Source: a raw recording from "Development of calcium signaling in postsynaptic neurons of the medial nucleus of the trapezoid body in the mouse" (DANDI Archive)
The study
The MNTB is an auditory brainstem relay of glycinergic neurons, each driven by a giant glutamatergic synapse, the calyx of Held. The authors image calcium in brainstem slices from mice aged one day to three weeks, spanning hearing onset at about day 12, while giving receptor agonists or trains of electrical stimuli, to ask how receptor-driven calcium signalling changes with age.

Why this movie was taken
It is one of many recordings across ages and agonists, not chosen for what it shows. A slice from a postnatal day 7 mouse (sex not recorded) receives NMDA, agonist of NMDA-type glutamate receptors; time and dose are not stored. Widefield GCaMP fluorescence brightens as calcium rises. Left: fluorescence, not bleaching-corrected. Right: dF/F against the first 40 s, with a rough regional bleaching correction; black -14.5%, dark grey no change, white +43.5%. The 100 frames cover 0 to 595 s, about 6 s apart (every second raw frame, pixels binned 4x4). Motion is uncorrected: paired light and dark edges suggest tissue movement, slow darkening may be bleaching, and bands or uniform shifts may be optical. Focus is not tracked. Scale not recorded; the view may be rotated or mirrored.

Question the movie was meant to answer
Does calcium in MNTB neurons at this age change when NMDA is applied and, if so, in which cells, when and for how long?

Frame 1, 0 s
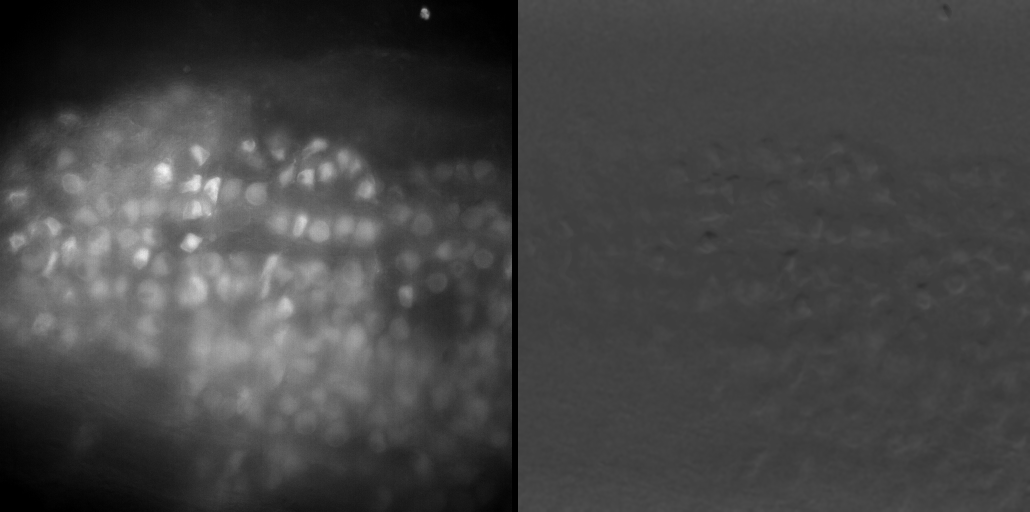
MNTB principal neurons are at rest in this slice, packed as round cell bodies in rows. The dark bands between the rows are probably trapezoid-body axon bundles, which carry the input from the cochlear nucleus. In the intact brain each calyx of Held releases glutamate onto one cell body. AMPA receptors provide the fast drive, NMDA receptors a slower current that also admits calcium, and the neuron converts this into glycinergic inhibition of its targets. At P7, before hearing onset, the calyces are still maturing. Slow NMDA currents are known from the immature MNTB; with age they quicken (PMC4929335), and reports differ on how far they decline.

Bath NMDA tests the receptors without calyx transmission, though it may also act on the terminals, which carry NMDA receptors in P7-9 rats (PMC5541344). Calcium could enter the neurons through NMDA receptors, and through voltage-gated channels if the cell depolarises; magnesium block limits the first route at rest.

GCaMP fluorescence varies widely between neurons. Some dimmer cells appear as rings, consistent with indicator kept out of the nucleus, while a few very bright, angular or filled cells may express more, hold high calcium, be damaged or simply lie nearer focus; raw brightness cannot separate these. The dF/F is nearly flat, as expected within the baseline window, and its faint paired crescents at cell edges fit slight tissue shift. No neuron shows a convincing calcium rise yet.

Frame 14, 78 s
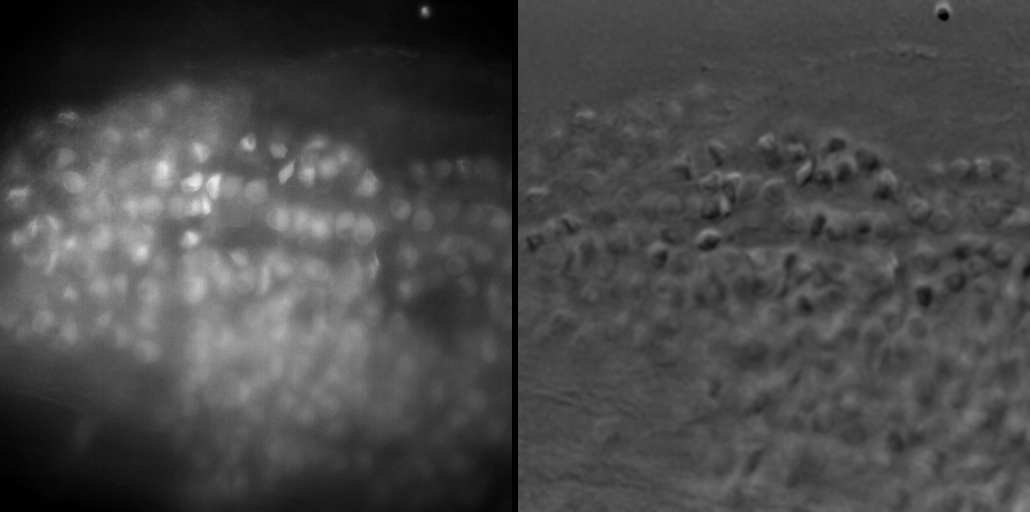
The MNTB neurons show no convincing NMDA response yet; the slice itself is shifting, sideways and probably in depth. From about 36 s, still within the baseline window, dF/F contrast grows steadily across the nucleus. Many previously sharp cell bodies in the upper cluster and along the rows darken while their surroundings lighten, and the deeper-packed field blurs. Meanwhile an angular cell in the upper cluster and ring-like cells at one flank sharpen, as if neurons at another depth were entering focus. The bright speck outside the nucleus, which should not answer NMDA, slides by the same small distance and direction as the neurons, so the whole slice is moving.

Calcium entry would be expected to brighten whole somata, with neighbours rising on similar timing as drug arrives. Here dark cores and light rims or gaps dominate, and the nucleus as a whole hardly changes in brightness. A small rise in out-of-focus neurons or dendrites could hide in the diffuse lightening, and the dark somata cannot be read as falling calcium.

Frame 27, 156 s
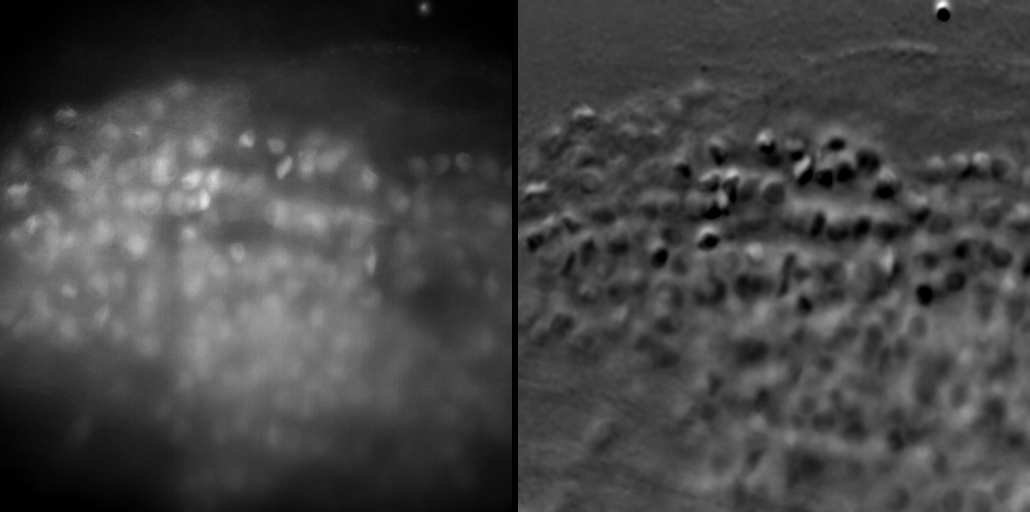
The MNTB neurons still give no convincing calcium response to NMDA; the slice keeps moving out of its starting focal plane, and the drift becomes more marked toward 156 s. The same somata that were dark at 78 s darken further without a clear onset, while their rows smear into continuous bands and light spreads into the gaps beside them. Many cells now pair a light edge with a dark one on a shared axis, as does the speck outside the nucleus, so the slice is also sliding sideways.

A few cells brighten gradually, including the angular one in the upper cluster and an elongated one at the end of the central row. They were already lighter than their neighbours, and probably are coming into focus.

NMDA-driven swelling could move tissue too, but this drift began during baseline and includes the speck, so a mechanical cause is likelier. A weak calcium rise could be hidden; a strong one shared across neurons should still lift the blurred rows.

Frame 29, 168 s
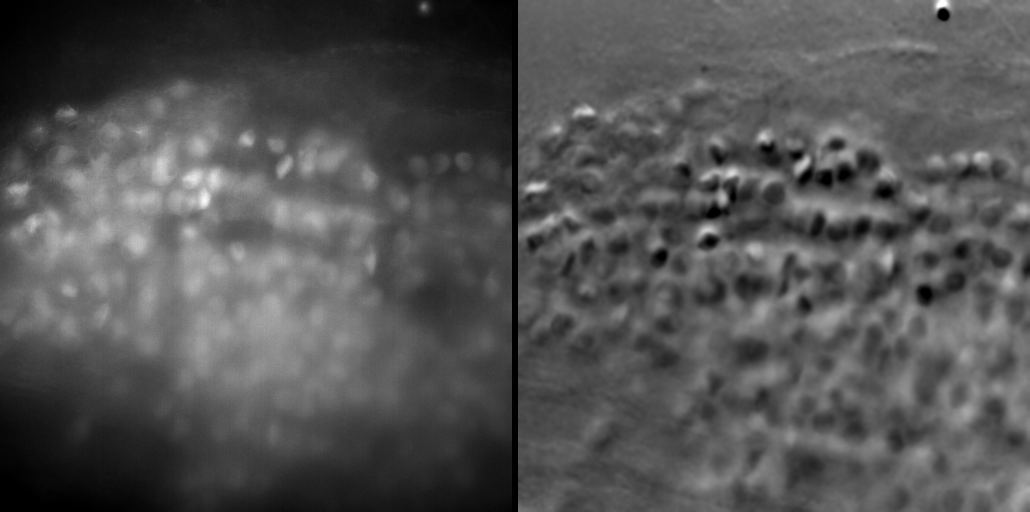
A few MNTB neurons are probably starting to take up calcium, the first sign of an NMDA response. Little changes until 162 s. By 168 s about ten of roughly a hundred traceable somata, most of them near one end of the upper flank, brighten above their immediate neighbours; almost none did so in the frames just before. The slice barely moves across this step and no matching cells darken, so sliding or defocus does not explain it.

NMDA receptors opening on these cells would admit calcium and depolarise them. The start in scattered cells suggests that they have better drug access, more receptors or a weaker magnesium block; the frames cannot tell which. Excitation from other cells is also possible.

A broad lightening is added on top. It is strongest in the tissue outside the upper flank and fades toward the opposite side of the nucleus. That smooth gradient does not follow the neurons, and over most of the nucleus it exceeds any cellular change, so it fits stray or added light, perhaps with some scatter from responding cells. It hides small responses elsewhere, and the dark somata stay unreadable. A true response should persist and spread in cells.

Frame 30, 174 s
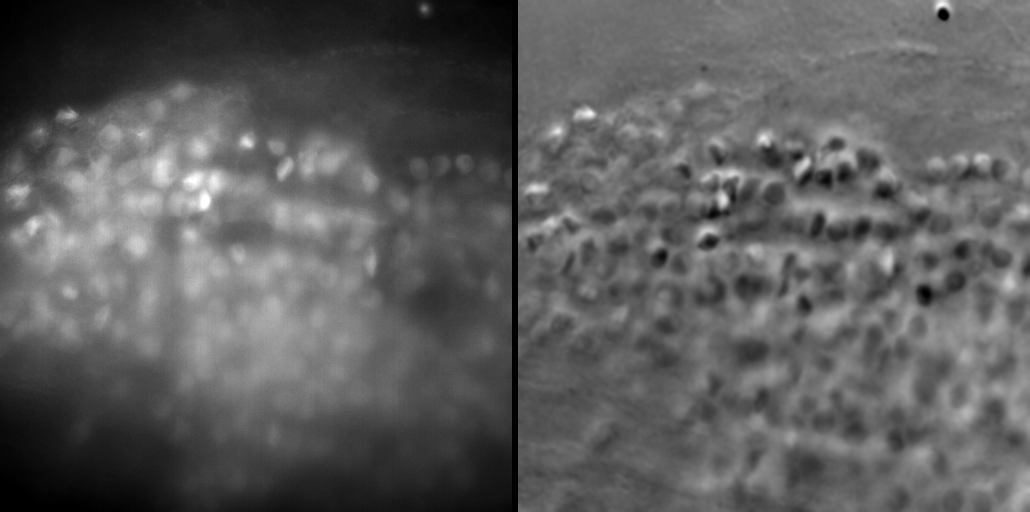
Neurons across the upper flank of the nucleus are probably taking up calcium, as the response spreads beyond the first scattered cells. Between 168 and 174 s many cell bodies there lighten together, and the neurons that began at 168 s brighten further. The flank gains two to three times as much fluorescence as the tissue just outside it. Somata in the central rows gain less, and the deeper field less than half as much as the upper flank, perhaps because drug reaches the flank first or because its cells respond more strongly.

The slice also slides abruptly in this step, by a small fraction of a cell diameter, and the speck outside moves with it. Some of the light and dark edges therefore come from movement, and single somata are hard to score. Sliding only shuffles light between a cell and its neighbours, however, so it should not raise the flank as a whole. The tissue outside lightens again too, so added light contributes part of the gain.

NMDA receptors opening on these neurons would admit calcium directly and, by depolarising them, through voltage-gated channels. Indirect excitation by their inputs is also possible. The rise must persist to be secure.

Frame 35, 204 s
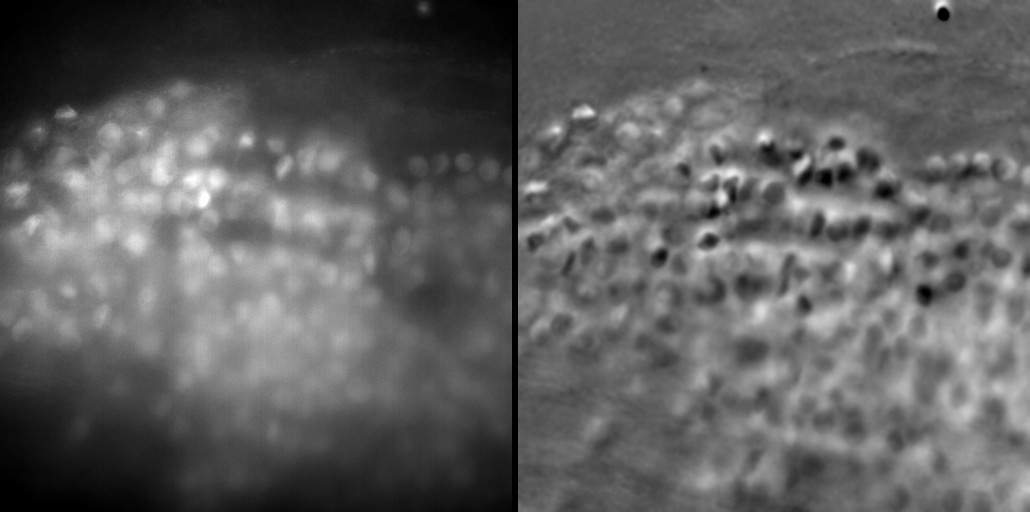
The NMDA response probably now involves much of the MNTB, strengthening the reading of calcium entry. From 174 to about 186 s somata of the upper flank and central rows gain further. Light then spreads through the deeper-packed field and between the central rows, building to 204 s in both dF/F and raw fluorescence. The tissue outside the nucleus meanwhile loses about half of its earlier gain by 192 s and then holds nearly level, so added light over the whole field cannot explain the rise. This also shows that the broad lightening around 168 to 174 s was at least partly optical, whereas the neurons that brightened then stay bright.

The sustained build-up fits drug diffusing into the slice and continued NMDA-receptor activation, with voltage-gated channels perhaps adding calcium. The deeper signal is diffuse, probably mixing out-of-focus somata, dendrites and neuropil. Many focal-plane somata remain dark relative to baseline, but their edge pairs move little. Their darkness still reflects the earlier drift and does not identify non-responders.

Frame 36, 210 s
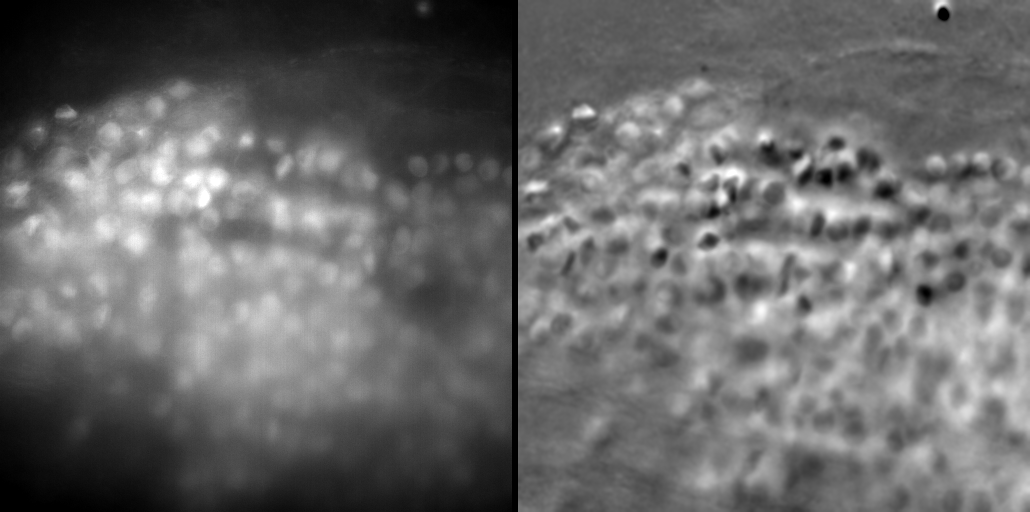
Calcium is probably rising faster in the MNTB, in the quickest single step of the response. Between 204 and 210 s cell bodies in the upper flank and cluster and in the rows beneath brighten in the raw fluorescence, and the deep field rises nearly as much as the rows, both in somata and in the spaces between them. The far end of the nucleus, including its line of round cells, gains about half as much, and the tissue outside hardly changes. The slice barely moves, so neither fresh sliding nor a field-wide light change explains this.

This second, broader surge on top of the slow build-up suggests neurons responding together. Depolarisation may be relieving magnesium block of NMDA receptors and opening voltage-gated calcium channels; local drug arrival could also set the timing. The light between somata may come from dendrites, neuropil or scatter from deeper cells. Several dark somata lighten slightly but remain below their drift-affected baseline, so the true size of their response cannot be read.

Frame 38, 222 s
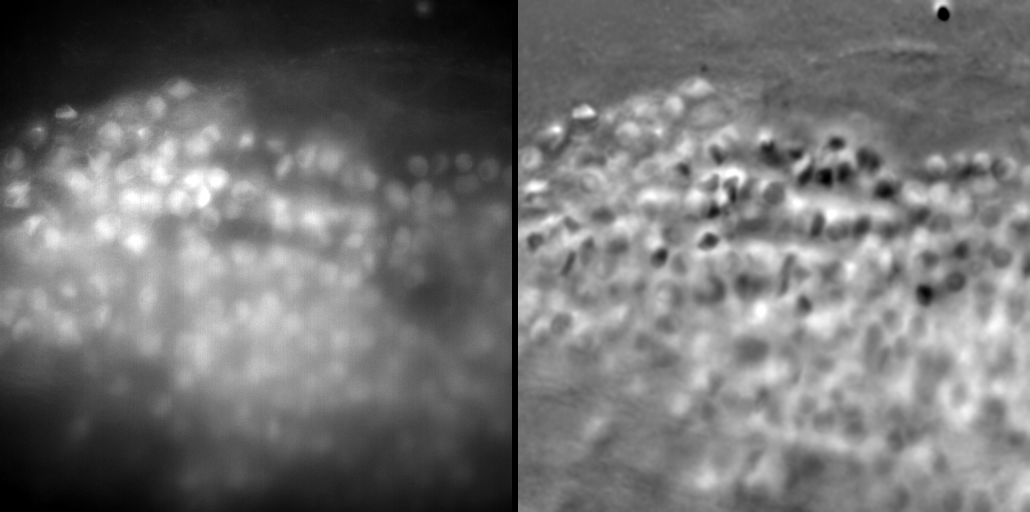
Calcium in the MNTB probably reaches its peak level in this interval. The surge continues to 216 s: round somata across the upper flank and cluster brighten further in the raw fluorescence, a cell body at the outer edge stands out whole, and a small group of neighbouring somata just below the line of round cells at the far end brightens too. By 222 s the gain has nearly stopped, apart from the deep field, which still lightens modestly. The surrounding tissue barely changes and the slice hardly moves, so movement is an unlikely cause.

Cell outlines gain contrast about in proportion to the overall brightness, as expected if the neurons themselves carry the rise rather than a veil of added light. The far group strengthens but is not newly recruited, since its region had already risen by about 186 s. A first rise followed by a larger second one suggests that entry through NMDA receptors was joined by further depolarisation, easing magnesium block and opening voltage-gated calcium channels; slower drug penetration is an alternative, and synaptic excitation could contribute.

Nothing has yet visibly recovered, which fits continuing receptor activation. The darkest somata remain unreadable because of the earlier drift.

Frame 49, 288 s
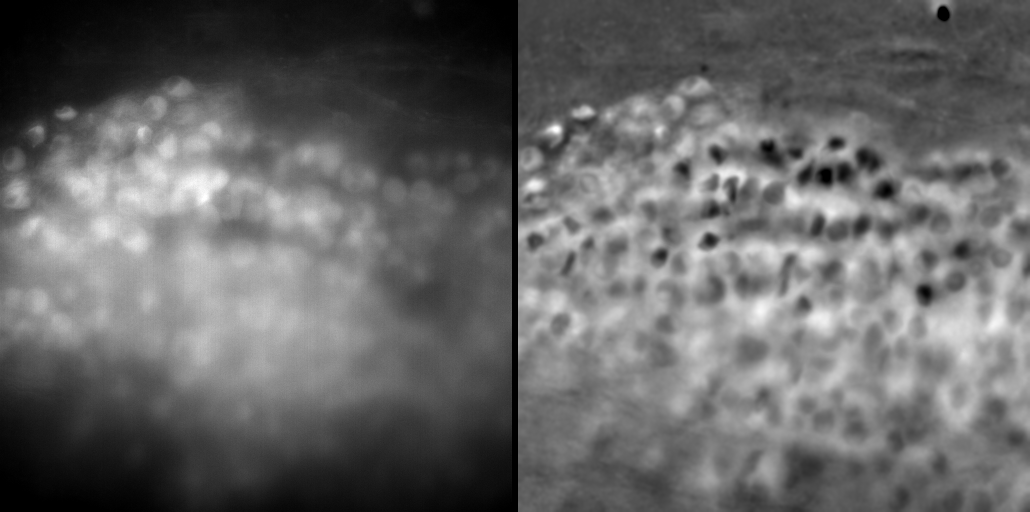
The MNTB probably stays calcium-loaded through most of this interval, on a plateau that sags slowly, while the slice resumes its drift in depth. The nucleus peaks at about 222 to 240 s. To 282 s it keeps much of its gain over the tissue outside, which is steady apart from a brief dip. This fits continued NMDA-receptor activation with entry nearly balanced by extrusion and buffering. No new wave of recruitment appears.

From about 234 s, deep somata melt into a smooth glow. The round cells at the far end blur and fade, while ring-like cells on the outer upper edge become crisper. Somata darken as the gaps beside them lighten, which is the mark of defocus rather than of calcium falling. The deep and far regions also lose brightness overall, so receptor desensitisation or slow clearance may contribute.

At 288 s the nucleus and the tissue outside dim together and the slice slides abruptly by a small fraction of a cell. This shared step is at least partly optical and cannot by itself be read as recovery.

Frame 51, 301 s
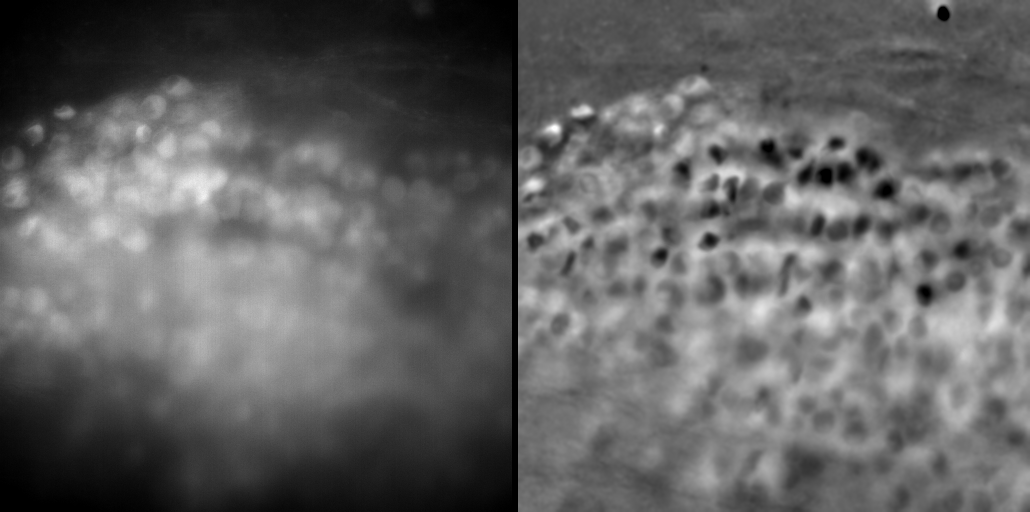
Calcium in the MNTB is probably falling from its plateau, the firmest sign of recovery so far. Between 288 and 301 s almost the whole nucleus dims in the raw fluorescence, including somata of the upper cluster and central rows and the glow of the deeper field. The tissue outside the nucleus brightens slightly over the same frames, as does the cell-poor tissue beside the deep field. Sliding is small, and defocus can blur cells but should not darken a whole nucleus this quickly, so a light change or movement explains this less well than the dimming at 288 s.

Compared with 282 s, the nucleus's excess over its surround has lost about a quarter in the upper flank and nearly half in the deep field. The loss is about five times faster than during the plateau. This is expected if calcium entry drops below extrusion by pumps and exchangers. NMDA washing out would fit such a shared, fairly abrupt fall best; receptor desensitisation or calcium-dependent inactivation could also reduce entry. Bleaching is too gradual to produce it. The excess is not gone, so recovery is incomplete.

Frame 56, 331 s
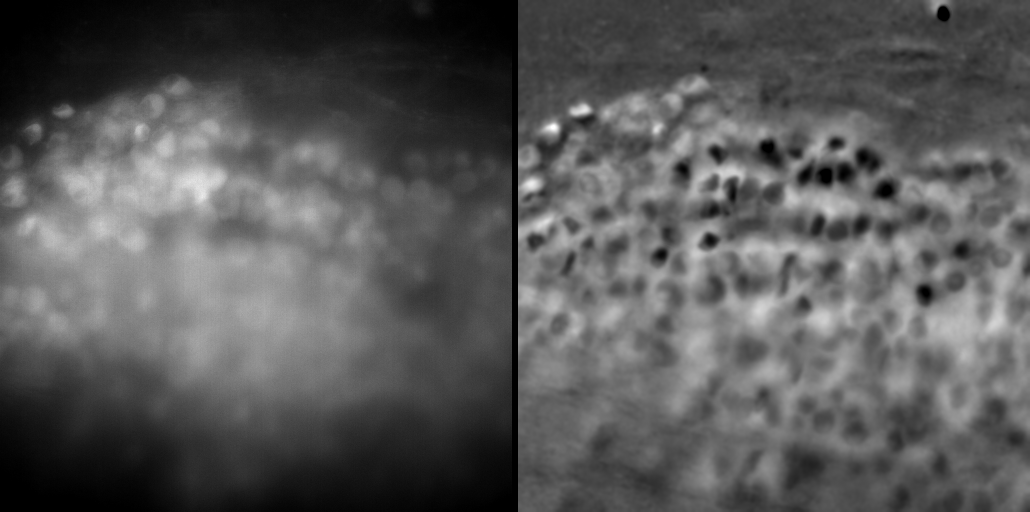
Calcium in the MNTB probably goes on falling, but more slowly. From 301 to about 325 s the deep field keeps dimming in the raw fluorescence, and somata in the upper cluster and central rows dim slightly, while the tissue outside the nucleus stays level to about 319 s. By then the deep field's excess over its surround is close to its level before the response, while the upper flank keeps a clear remainder. A fast fall followed by a slower tail fits extrusion finishing its work, with residual NMDA-receptor entry or mitochondrial calcium release slowing the end.

Defocus still progresses and spreads light out of the deep field, so its share of the loss cannot be separated from calcium clearance. By 331 s the nucleus and the tissue outside dim together and the slice slides abruptly again; that step is probably optical.

No cell or group falls clearly ahead of its neighbours, as staggered washout might produce. The continued loss relative to the surround supports the 301 s reading of recovery.

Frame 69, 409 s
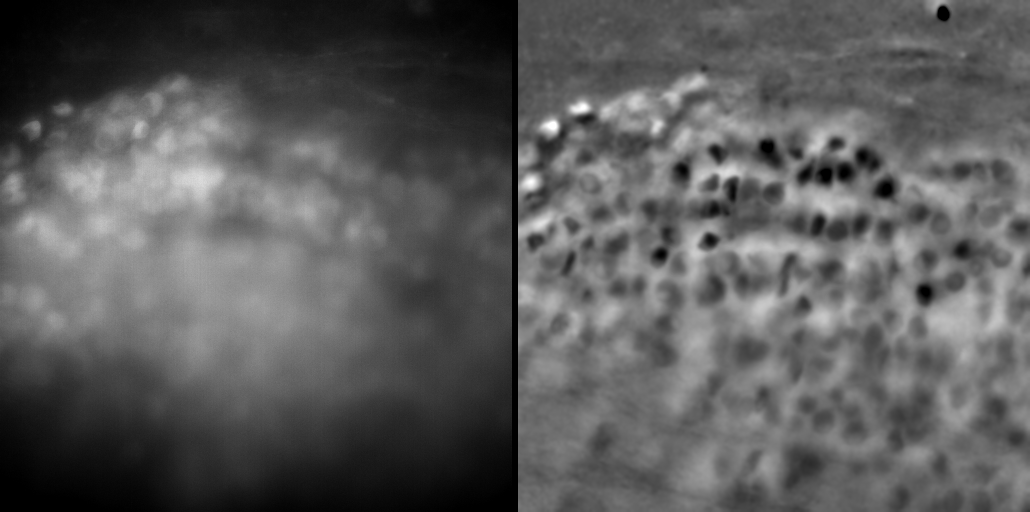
The MNTB shows no second response to NMDA, and whether its calcium is still raised becomes uncertain. The dimming at 331 s reverses in the tissue outside the nucleus by about 355 s, which confirms an optical cause. From then to 409 s the outside tissue is nearly steady, while the upper flank and central rows fade slowly and the deep field faster. By 409 s the deep field is dimmer in the raw fluorescence than before the response began. The lightness it still shows in dF/F therefore depends on the bleaching correction and is not good evidence of residual calcium.

Extrusion slowly overtaking residual NMDA-receptor entry could contribute to the fading, but bleaching and defocus spreading the neurons' light outward would look the same.

Defocus is clearly still progressing: round cells at the far end and in the upper cluster lose their outlines in the raw fluorescence, ring-like cells on the outer upper edge soften, and a fine fibre-like streak emerges in the surrounding tissue. The fading of single cells therefore cannot be timed as recovery. No soma or group brightens or falls sharply on its own.

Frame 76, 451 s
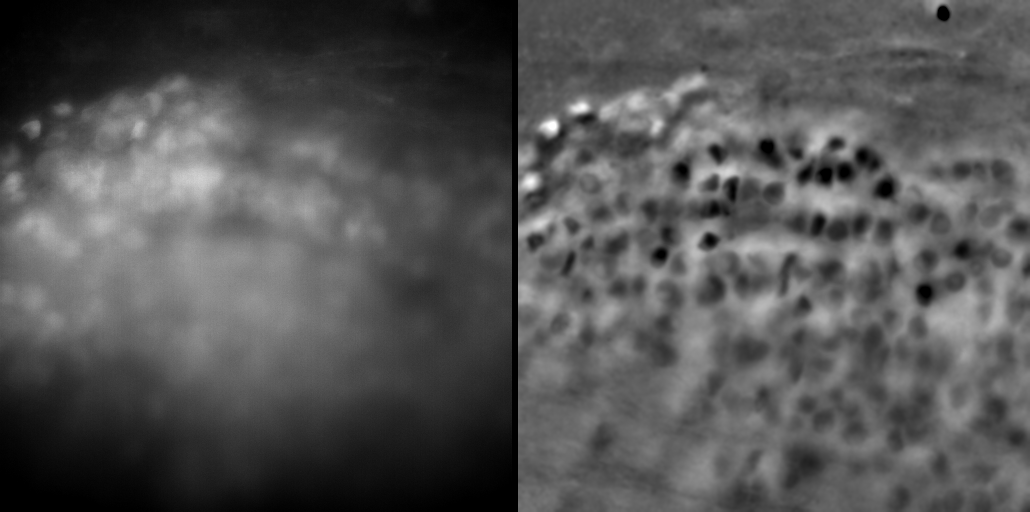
The MNTB fades steadily with no new response to NMDA, and this is weak evidence of calcium recovery. Between 409 and 451 s the deep field, central rows and upper flank lose fluorescence at an even pace, without a step, while the tissue outside the nucleus hardly changes. In dF/F the spaces between deep somata grey at least as much as the somata. Cell outlines, edge pairs and the fibre-like streak stay nearly fixed, so sliding contributes little, though the cells continue to soften.

Pumps and exchangers slowly overtaking residual NMDA-receptor entry could produce a shallow, shared decline. However, the deep field is already dimmer than before the response, so loss of extra calcium cannot be the whole cause. Bleaching and slow defocus are likely parts of it; loss of indicator from stressed cells is only a guess. The nucleus fades several times faster than it did before NMDA, so bleaching at that early rate would not suffice either.

No soma falls or brightens on its own, so the frames give no cell-by-cell order of recovery.

